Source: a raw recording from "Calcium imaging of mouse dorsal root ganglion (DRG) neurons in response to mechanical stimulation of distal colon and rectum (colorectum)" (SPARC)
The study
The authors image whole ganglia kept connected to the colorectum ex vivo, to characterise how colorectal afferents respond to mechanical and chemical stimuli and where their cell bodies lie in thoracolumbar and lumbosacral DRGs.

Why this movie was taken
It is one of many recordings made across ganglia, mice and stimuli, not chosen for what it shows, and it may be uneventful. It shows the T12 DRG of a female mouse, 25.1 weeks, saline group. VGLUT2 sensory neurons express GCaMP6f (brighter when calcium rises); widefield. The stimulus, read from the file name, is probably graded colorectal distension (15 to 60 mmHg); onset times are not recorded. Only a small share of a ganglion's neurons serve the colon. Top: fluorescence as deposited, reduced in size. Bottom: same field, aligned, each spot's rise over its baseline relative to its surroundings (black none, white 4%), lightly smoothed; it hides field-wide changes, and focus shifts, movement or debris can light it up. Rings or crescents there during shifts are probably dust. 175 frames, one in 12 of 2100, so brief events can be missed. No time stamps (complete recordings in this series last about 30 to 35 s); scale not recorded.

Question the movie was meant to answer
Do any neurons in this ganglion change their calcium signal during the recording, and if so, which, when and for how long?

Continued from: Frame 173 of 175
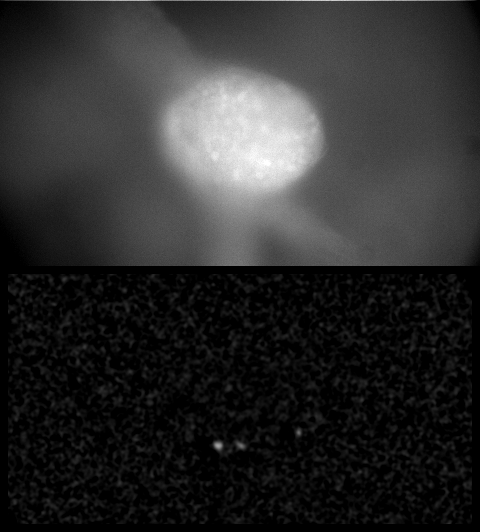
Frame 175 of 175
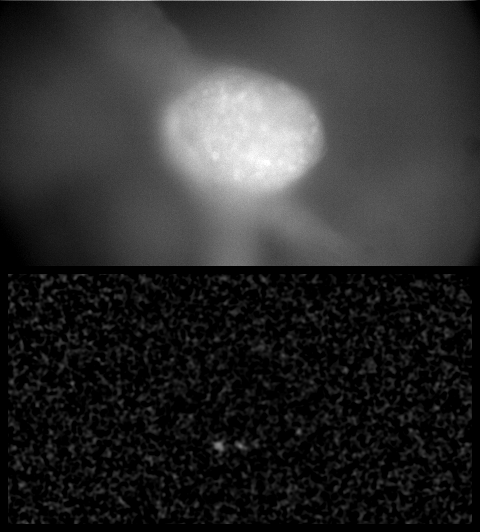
No neuron clearly starts or stops firing in these last 0.4 s or so. The third neuron and the renewed one beside it still hold raised calcium as recording ends, so their full durations are unknown. The margin neuron stays at about half its former level through 175. The noisier background in the last frame comes from averaging at the end of the recording, and faint flecks deeper in the ganglion do not rise above it.

Over the whole recording, a handful of somata probably showed staggered rises of a few percent. A small compact neuron deep in the ganglion fired about a dozen brief flashes in one place, each rising within about 0.2 s and fading in under a second, the clearest sign of spike-like calcium transients. The early interior neuron gave the cleanest longer transient, about 3 s, while the small neuron and the margin neuron stayed raised for many seconds. Two edge somata each came back after 20 s or more. Most of the ganglion showed no local rise. Without onset times, this could be ongoing firing, a response to colonic stretch, or partly focus change.

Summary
VGLUT2 sensory neurons in this T12 ganglion carry GCaMP6f. When spikes invade a soma, voltage-gated calcium channels open and the sensor brightens; pumps and buffers then dim it. Times assume about 0.2 s per frame.

Most somata showed no local rise. Two compact sources were already raised at frame 1. The sharp one faded over about 10 s, and the margin spot was lost after about 21 to 23 s. An interior neuron probably fired from about 1 to 4 s, and neighbours along the flank rose and fell separately between about 2 and 8 s. From about 8 s, somata nearer the margin spot became active in turn. A small neuron there had its main bout from about 12 s and stayed raised, with dips, until about 25 s. A cell just beyond the margin spot (the margin neuron) brightened from about 19 s, strengthened again near 23 s and had halved by the end. Meanwhile a compact neuron deeper in the ganglion flashed briefly about twelve times. Two neighbouring edge somata, both active earlier, were raised again at the end. The ganglion stayed in focus throughout, but local tilt or small movements may explain some of this.

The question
The movie answers this partly. Some neurons probably changed their calcium, by a few percent. The compact neuron gave the most spike-like signals: brief flashes near frames 8, 35, 47, 60, 98, 114, 121, 126, 130, 151, 156 and 162, each rising within about 0.2 s and fading in under a second. The interior neuron gave the cleanest longer transient, about 3 s (frames 4 to 20). The small neuron was raised for about 14 s after its second onset (frames 59 to 127), and the margin neuron for about 16 s (frames 94 to 175). One edge soma was raised for about 2 s (frames 29 to 39) and again from 152, with a gap around 163 to 169. Its neighbour was raised for about 3 s (frames 40 to 55) and again from about 145; both outlasted the recording. The broad patch beside the vanished sharp spot (frames 20 to 112) is less secure. Without onset times, none can be assigned to colonic distension, and an exact count is not possible.

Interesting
1. Both edge somata active at the end lie exactly where somata fired at frames 29 to 39 and 40 to 55, so two adjacent neurons probably each fired bouts more than 20 s apart. This is fairly likely; a recurring local focus effect could mimic it. Tracing both cells through all 2100 frames, with and without distension, would test it.

2. The compact flashing neuron and the small neuron also brighten, at the same places, in a second recording of this ganglion (Lyr2), where the compact one again pulses repeatedly. That makes stray debris unlikely. Repeated discharge with no fixed rhythm could be ongoing firing rather than a graded response to stretch. In other DRG work GCaMP6f separates single spikes up to 4 Hz (PMC6513768), so the unskipped frames could count them; timed distension would test the link.

3. The small and margin neurons held calcium far longer than one GCaMP6f transient. This could be tonic firing or slow clearance; a local focus shift is possible, and I am unsure which. Blocking sodium channels with TTX plus a Nav1.8 blocker, or recording the nerve simultaneously, would separate them. Active neighbours often took turns, but glial coupling is only a guess: in uninjured ganglia, glial calcium was not time-locked to neuronal firing (PMC11024818).

